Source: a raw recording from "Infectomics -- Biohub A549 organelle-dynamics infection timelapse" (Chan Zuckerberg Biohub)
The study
Live A549 human lung adenocarcinoma cells carrying fluorescent reporters are imaged in 3D over time on Mantis, a label-free and light-sheet microscope, in three wells: uninfected, dengue virus (MOI 5) and Zika virus (MOI 5), 81 fields per well.

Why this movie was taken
It is one field of the uninfected control well, B2 (no virus or vehicle added), for comparison with the infected wells. It was not chosen for what it shows and may be uneventful. Left: fluorescence, green = CAAX-mScarlet (plasma membrane), magenta = H2B-IFP (nucleus). Right: label-free phase of the same field, one plane. There are 11 frames, 120 min apart, from 5 h to 25 h after the other wells were infected (taking the archive's 'hours post perturbation' as the first frame); 0.260 µm per pixel. Fluorescence is a projection that may not span the full cell depth, shown with gamma 0.7 and fixed contrast; the brightest parts can saturate. Bleaching, drift and focus are uncorrected. Fields of one well can overlap, so they are not independent replicates.

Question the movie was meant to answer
Without virus, what do the cells' membranes, nuclei and label-free appearance do over this period, as a baseline for the infected wells?

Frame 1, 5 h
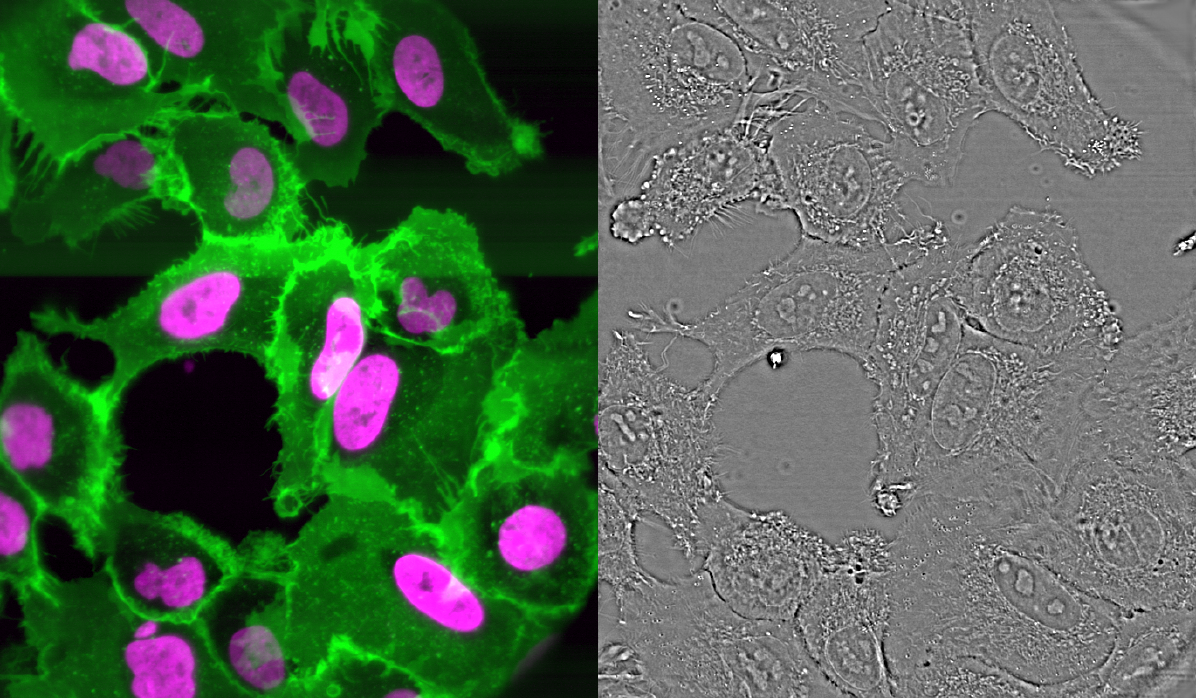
These uninfected A549 cells are a living, partly confluent epithelial layer, spread, adhering to one another and in interphase, with no condensed mitotic chromosomes or rounded cells. CAAX-mScarlet, anchored by a lipid tail to the inner face of the plasma membrane, is strongest where membranes fold, overlap or meet at contacts. H2B-IFP marks chromatin; nucleoli exclude it, leaving dark patches that match the dense bodies inside nuclei in phase.

Around the central cell-free gap, cells hold smooth, inward-curved edges between anchored corners, a shape that usually reflects actomyosin tension between adhesions. Fine spikes at other margins are probably filopodia or retraction fibres, so these edges are likely to move. Granules crowd the perinuclear cytoplasm in phase, probably a mix of lysosomes, lipid droplets and other organelles. Membrane signal crossing some nuclei suggests neighbours overlapping in the projection.

H2B level varies between cells, probably through reporter expression or chromatin content. One nucleus is deeply lobed and another has a small chromatin body beside it, possibly a micronucleus; such irregularities are common in this aneuploid line.

In infected cells, flaviviruses remodel the ER and can cause rounding or death. This well tests how much migration, division, granularity and spontaneous death occur without virus.

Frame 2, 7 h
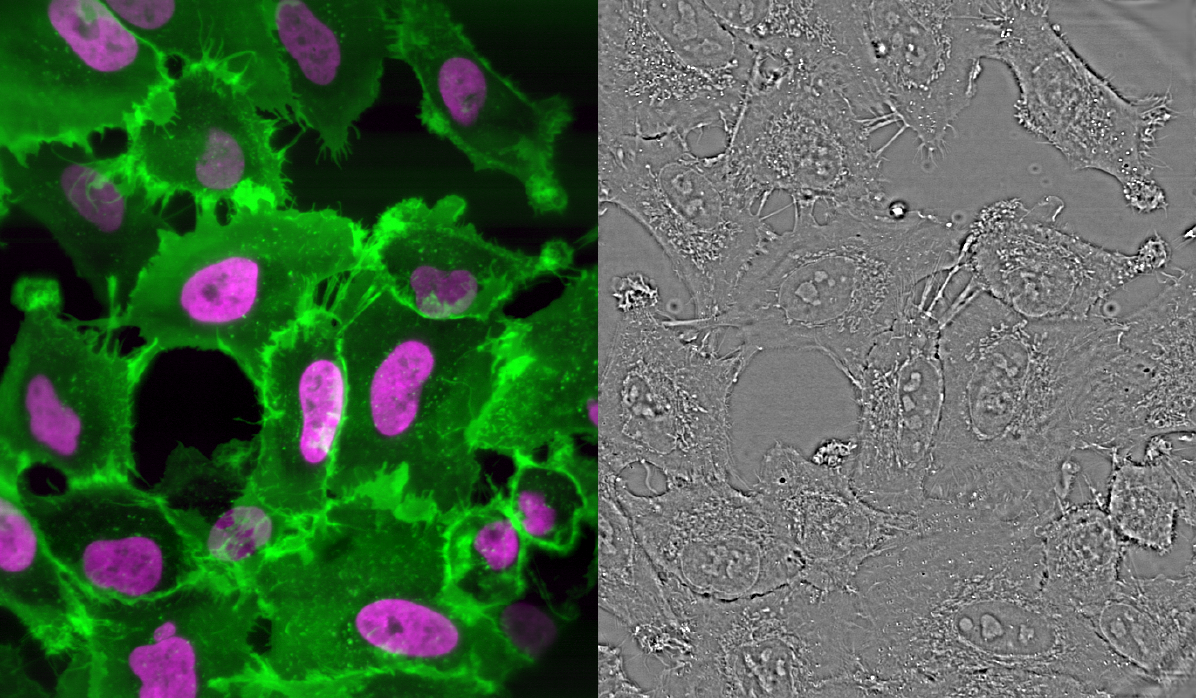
One cell at the layer's edge has most likely divided since 5 h. Where it had a single large, round nucleus, there are now two adjacent, smaller H2B nuclei, each in a compact, strongly outlined cell. Their chromatin is no longer packed into mitotic plates, so the daughters have probably re-formed their nuclei but have yet to spread fully. Mitosis itself fell between frames, but in cultured human cells it typically lasts about an hour, so it would fit.

The other cells are migrating and rearranging contacts. The central gap has shrunk to roughly half its 5 h area as its borders shifted inward, and a thin lamella has entered from below. A dim nucleus from below the gap has probably followed, moving roughly 33 µm, as expected of actin-driven crawling. Above the gap, separating neighbours remain joined by taut membrane strands, probably retraction fibres or adhesive tethers. The two touching nuclei have moved apart on either side of a visible cell border.

The possible micronucleus now looks joined to its nucleus, so a nuclear bud seems more likely.

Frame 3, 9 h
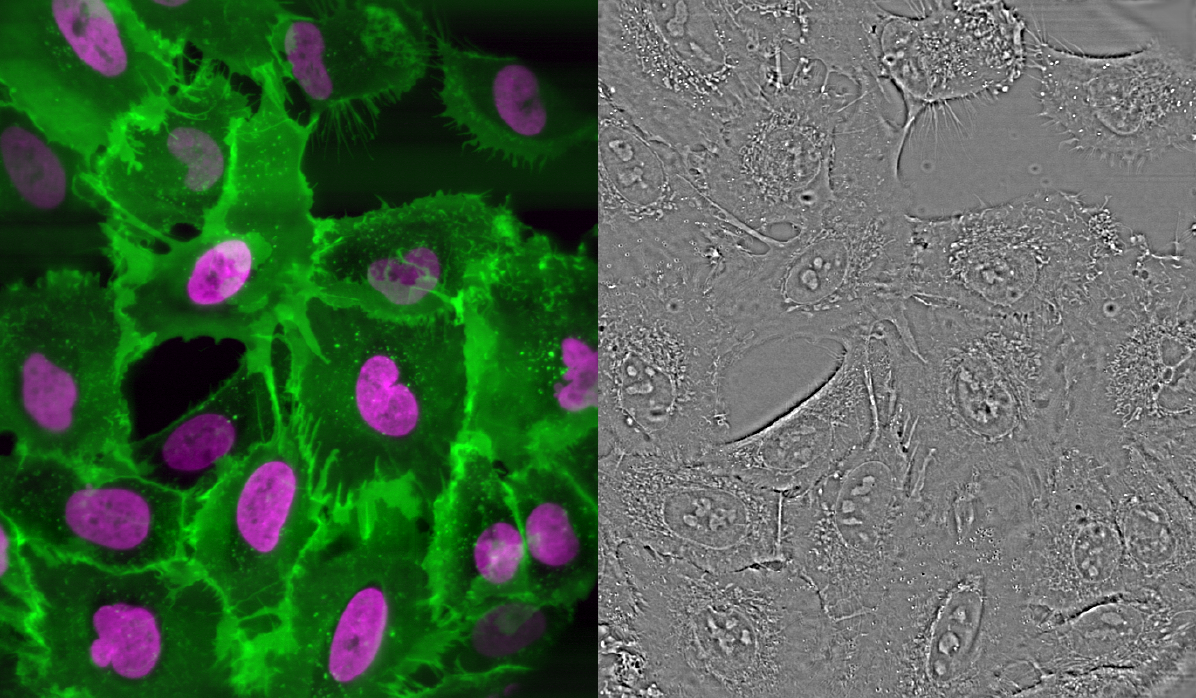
The two presumed daughters are returning to interphase and re-spreading, which supports a division before 7 h. Their compact, strongly outlined bodies have flattened into the layer, and their nuclei are larger, with distinct nucleoli in phase. Regrowth like this normally accompanies chromatin decondensation, nuclear import and renewed ribosome production in G1.

The layer is still exchanging neighbours. The dim-nucleus cell has crawled out from under adjacent membrane to the central gap, narrowing it with a taut, curved edge. The elongated-nucleus cell beside the gap has moved the opposite way by nearly 30 µm, trailing strands still attached above, most likely retraction fibres. Its right-hand neighbour's nucleus has become deeply notched, so nuclear outline can change reversibly or otherwise within two hours without virus; cytoskeletal force is a plausible cause.

At the upper free space, one cell has withdrawn its ruffled tail and broadened, while another bears long, fine retraction-like fibres. No death or new mitosis is visible.

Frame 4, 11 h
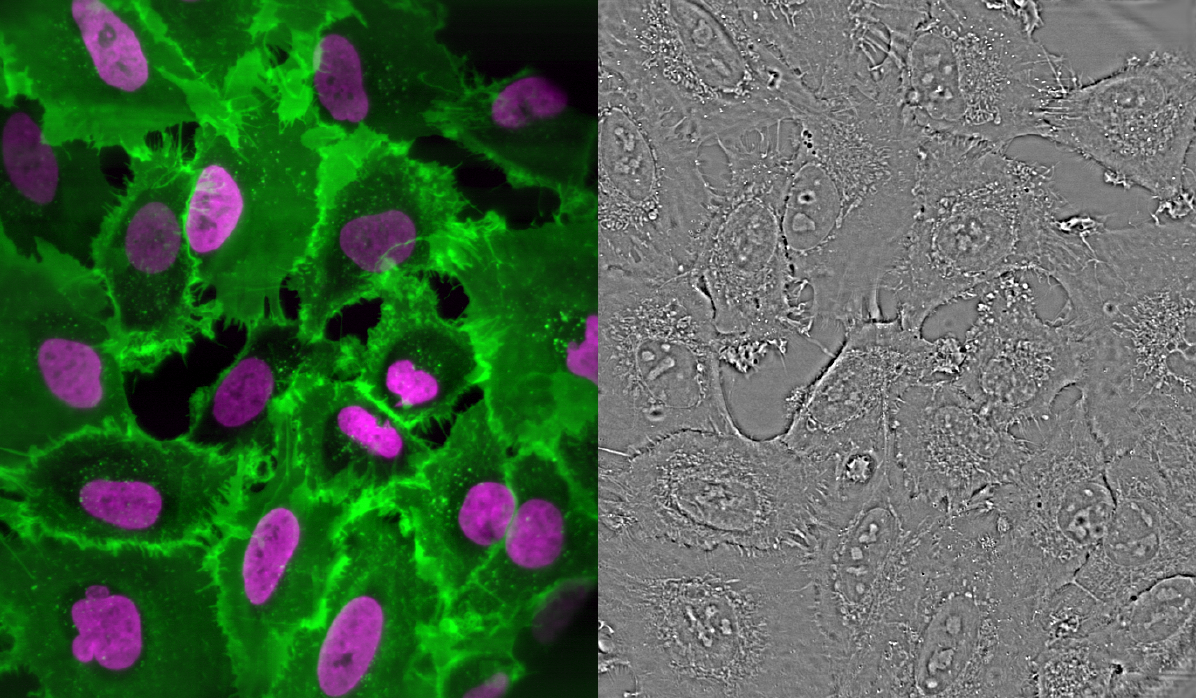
The cell with the deeply notched nucleus has almost certainly divided since 9 h. Two small nuclei with dense H2B signal now lie on either side of a straight, strongly labelled membrane border, most likely the cleavage plane. Their chromatin is still compact and irregular, so they are probably in late telophase or very early G1. At 9 h the mother nucleus still had nucleoli, placing condensation, segregation and cytokinesis within two hours. The notch may have been a pre-mitotic indentation, but one frame cannot link the two. Mitotic rounding probably pulled in the mother's broad sheet, which would explain the new gaps and bristling fibres around the daughters.

The earlier daughters remain paired as separate interphase cells. Elsewhere, spreading cells have covered much of the upper free space. The bright-nucleus cell has withdrawn from the central gap, leaving stretched strands, while its dim neighbour has moved the opposite way about 24 µm and its kidney-shaped nucleus has become oval, showing that such indentations can reverse.

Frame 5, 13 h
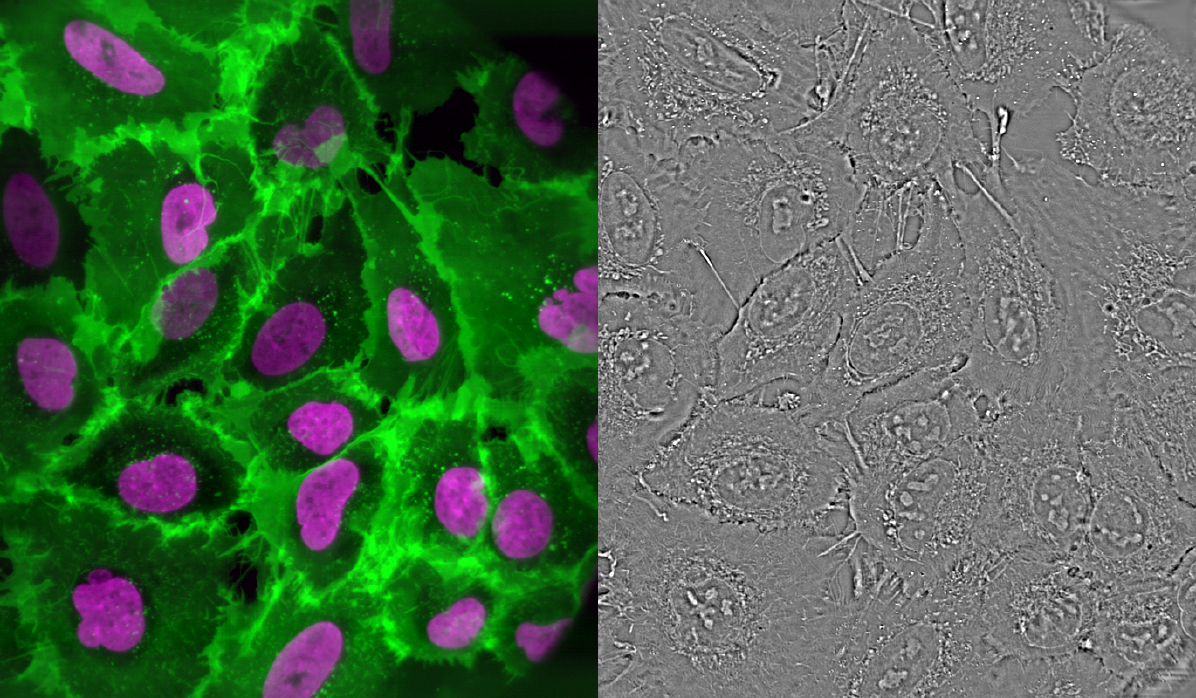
The new daughter cells have entered G1. The dense telophase chromatin seen at 11 h is gone, and every nucleus nearby now has larger, paler H2B with nucleolar gaps, matched by nucleoli in phase. The daughters are most likely the bright nucleus that has moved up and the rounder one below it, now about 35 µm apart: they match in size and in total H2B. The elongated nucleus beside the straight membrane border is half as large again and matches the elongated interphase nucleus seen below the pair at 11 h, so that border probably now separates a daughter from an older neighbour. Newborn cells can therefore part widely within two hours.

The layer has sealed most of the central gap. The dim-nucleus cell has crawled into it and spread, and neighbours have closed in, leaving small holes. Probably lamellipodial spreading did this, helped by daughters flattening after division. Above, a granular cell appears to have moved about 32 µm away, leaving long straight fibres, most likely retraction fibres.

Several nuclei are newly indented, while the deeply lobed nucleus remains lobed, so its shape is more persistent. No mitosis or death is visible.

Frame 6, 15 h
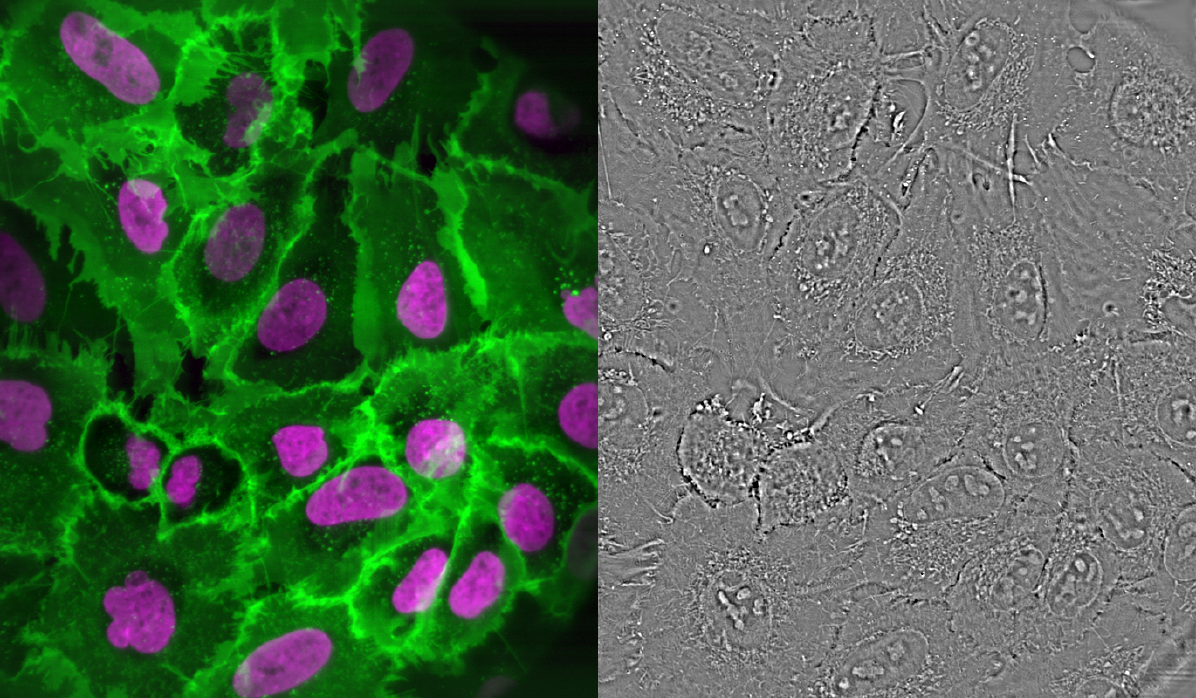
A third cell has divided since 13 h, and its daughters are just leaving mitosis. The dark-cytoplasm cell at the lower left had one indented interphase nucleus with nucleoli. In its place sit two compact, thick-edged cells, each with a small, irregular H2B nucleus, pressed together at a border that is probably the cleavage plane. Phase shows granular, still-rounded bodies without clear nucleoli, fitting late telophase or very early G1. Both nuclei lie near the shared border, perhaps drawn back there after anaphase. The mother's rounding probably helped open the new gaps above the pair.

This mother was indented beforehand, like the previous one, but several other indented nuclei have not divided, so a notch predicts mitosis poorly.

Elsewhere, migration continues: the dim-nucleus cell that lay below the bright, notched one has moved about 20 µm up and sideways and now lies diagonally beside it, and spreading neighbours have nearly closed the upper gap. No death is visible.

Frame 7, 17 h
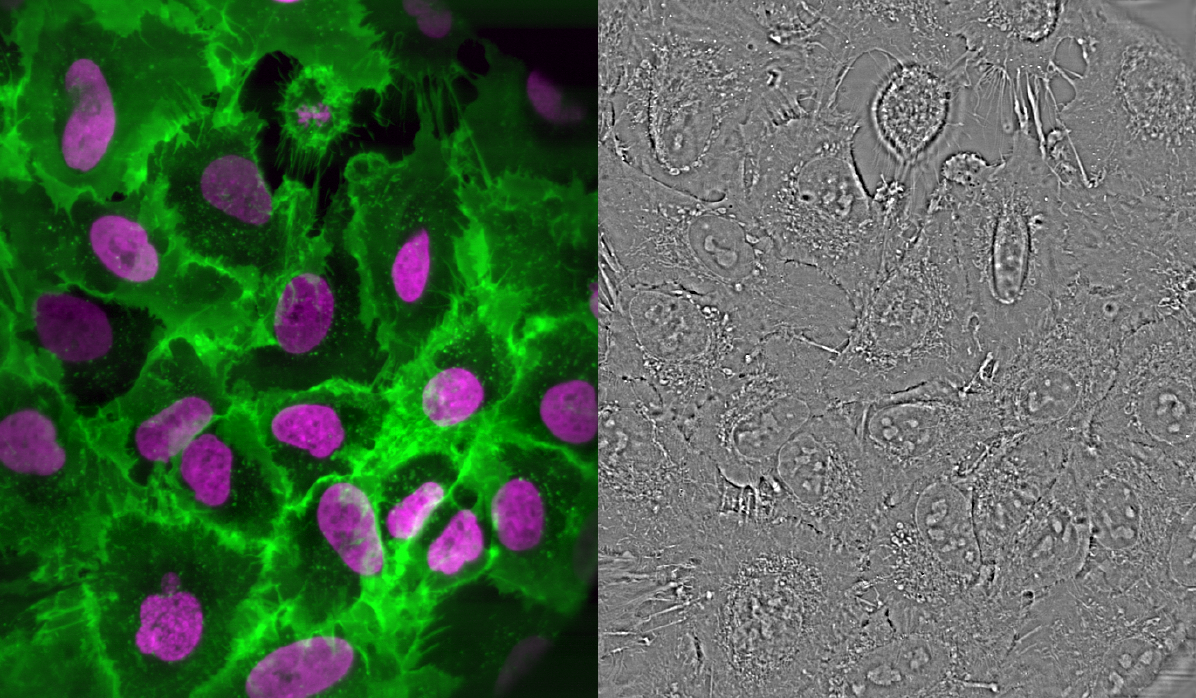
A fourth cell has rounded up, most likely for mitosis. The dim, indented nucleus near the top has given way to a small, irregular H2B mass at the centre of a compact body, granular and thickly outlined in phase, with fibres radiating to its former footprint. Chromosome condensation and cortical actomyosin tension would explain this. The chromatin could be in prometaphase or metaphase; early apoptosis is possible, so whether daughters appear will decide. Its withdrawal probably reopened the surrounding gap.

The third pair of daughters has entered G1 and spread: their nuclei are much larger, with nucleoli in phase, and their thick edges have flattened into the layer, which supports the division proposed at 15 h.

The persistently lobed nucleus is now more compact, with coarser chromatin, less distinct nucleoli and a clearer small bud. That could be early prophase, though focus may contribute. Elsewhere cells keep crawling and nuclei rotating; the nucleus right of centre has narrowed, perhaps squeezed as its cell elongates.

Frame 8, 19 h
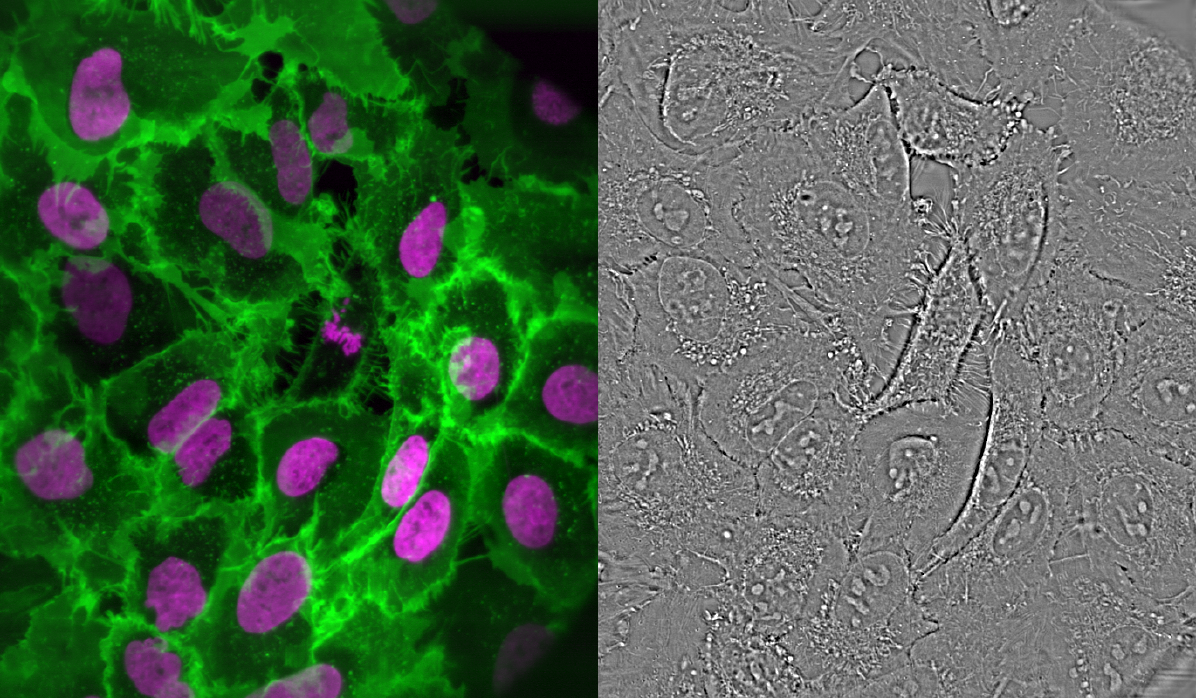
The fourth cell has completed mitosis, ruling out the apoptosis considered at 17 h. Two small, dim H2B nuclei now lie where it had rounded up. Their chromatin is decondensed and their bodies are respreading, consistent with early G1, although both cells remain granular and thick-edged in phase.

A fifth cell has entered mitosis near the centre. Its dim, oval interphase nucleus has been replaced by compact, ragged chromosomes with small outlying pieces, probably prometaphase or an incompletely aligned metaphase. The cell has retracted but is elongated rather than round, with many short fibres, probably retraction fibres, anchoring its sides. Incomplete rounding or pulling by neighbours could explain this; its outcome should show whether the chromosomes align.

The lobed nucleus has most likely divided too: two smaller, irregular nuclei occupy its area, the fully visible one with about two-thirds of its H2B signal, supporting the prophase suggested at 17 h. A small round chromatin body touches the lower one. It may be the old bud carried through division or a new micronucleus; HeLa cells entering mitosis with micronuclei often produce daughters with more (PMC2851613). The large nucleus formerly beside the bright pair has probably migrated about 26 µm toward these two.

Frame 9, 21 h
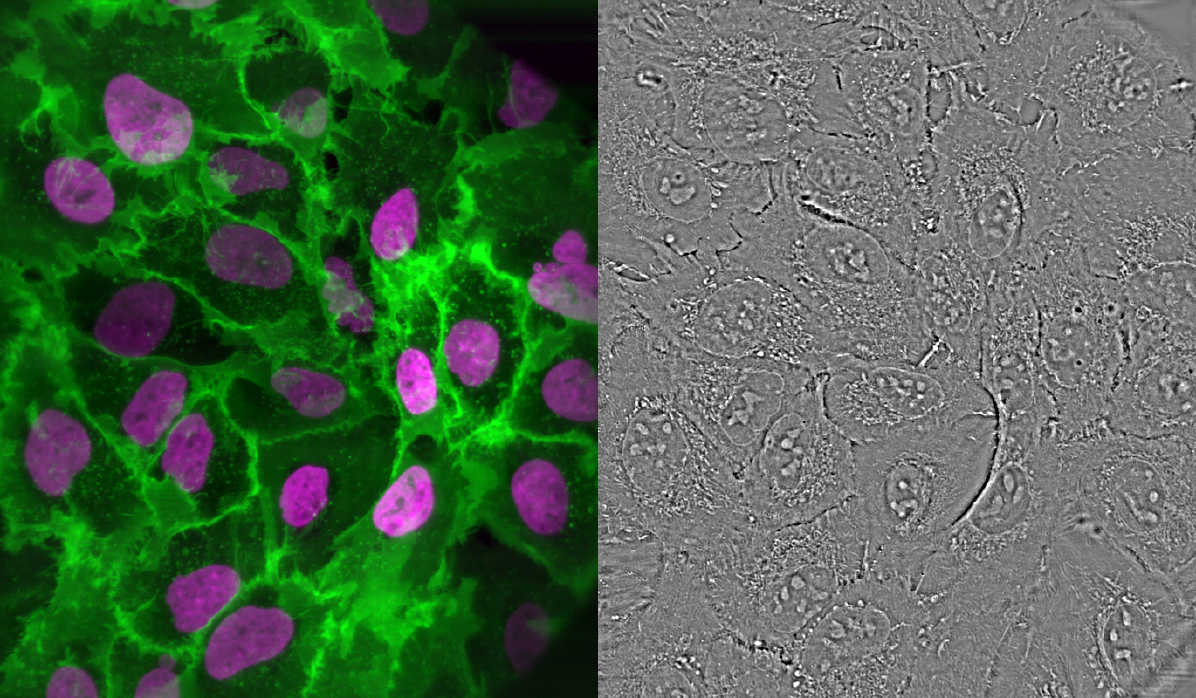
The fifth cell has most likely completed mitosis despite its incomplete rounding. Two dim interphase nuclei now lie about 26 µm apart along its former long axis, and phase shows nucleoli in the lower one. The short fibres and surrounding gaps are gone, replaced by broad sheets and continuous borders, so the daughters and their neighbours have probably respread into that space.

The two nuclei differ in shape but have nearly equal total H2B: the lower is a smooth oval, the upper knobbly and multilobed. Chromosomes that lag or segregate unevenly can produce such lobes in other cells, and the outlying pieces at 19 h would fit, but the equal H2B argues against a gross imbalance, and crowding by neighbours could also deform it.

The fourth cell's daughters have flattened and separated, although one still has a thick edge. The lower nucleus from the lobed mother still has a small round chromatin body beside it. The upper bright nucleus has moved about 24 µm, parting from its partner, evidence that neighbour exchange continues even with the layer nearly closed. A lobed nucleus with a bud, which has hovered at the right-hand margin since 9 h, has moved back into view. No new mitosis or death is visible.

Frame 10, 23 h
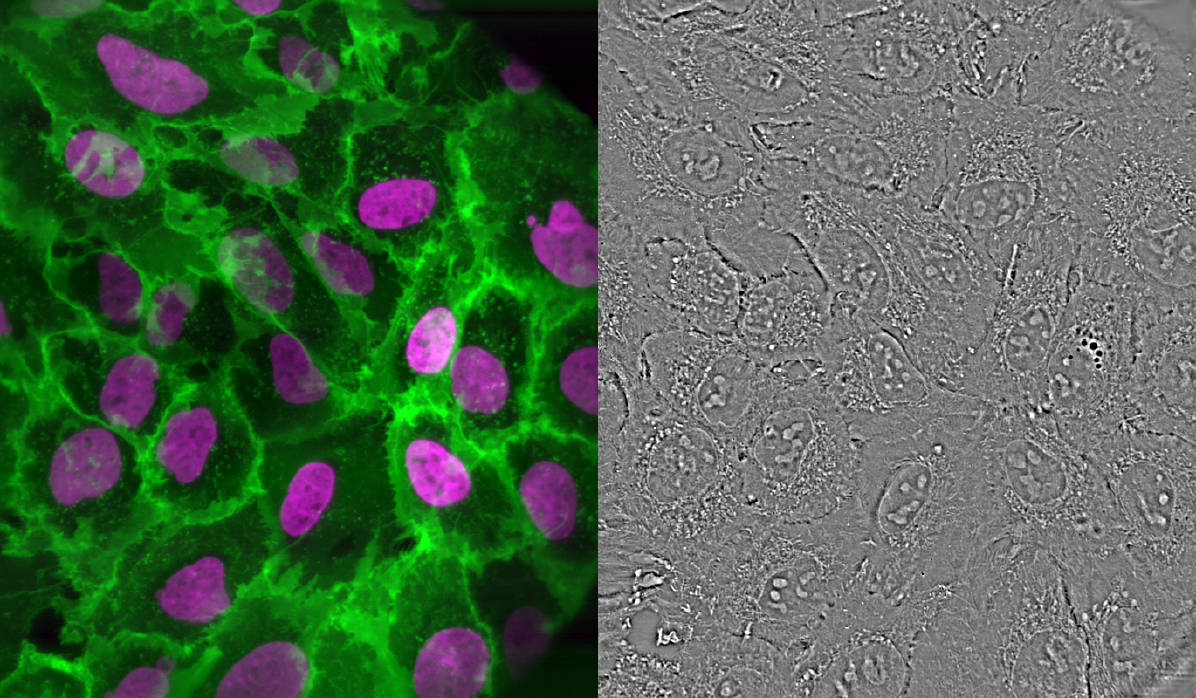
A sixth cell has divided. The dark-cytoplasm cell at the left, which had one large, dim interphase nucleus at 21 h, is replaced by two smaller, similarly dim H2B nuclei about 14 µm apart, with nearly equal total H2B, each a little over half the mother's. Their bodies are compact, granular and thick-edged in phase, as in the earlier daughters, so these are probably in early G1 and respreading.

The fifth cell's upper daughter, if tracked correctly, has lost its knobbly lobes and become a smooth, elongated nucleus. This weakens missegregation as the cause; nuclear re-expansion or relief from crowding fits better. The lobed nucleus at the right keeps its small bud.

In a cell right of centre, a few scattered round bodies at 21 h have become a cluster of about six beside its nucleus, each 1–2 µm wide. They are dark in phase, where dense nucleoli are bright, so they are probably fluid-filled vacuoles such as macropinosomes or swollen endosomes. Vacuolation in the infected wells is therefore not by itself evidence of virus. Neighbours continue crawling and turning, without clear death.

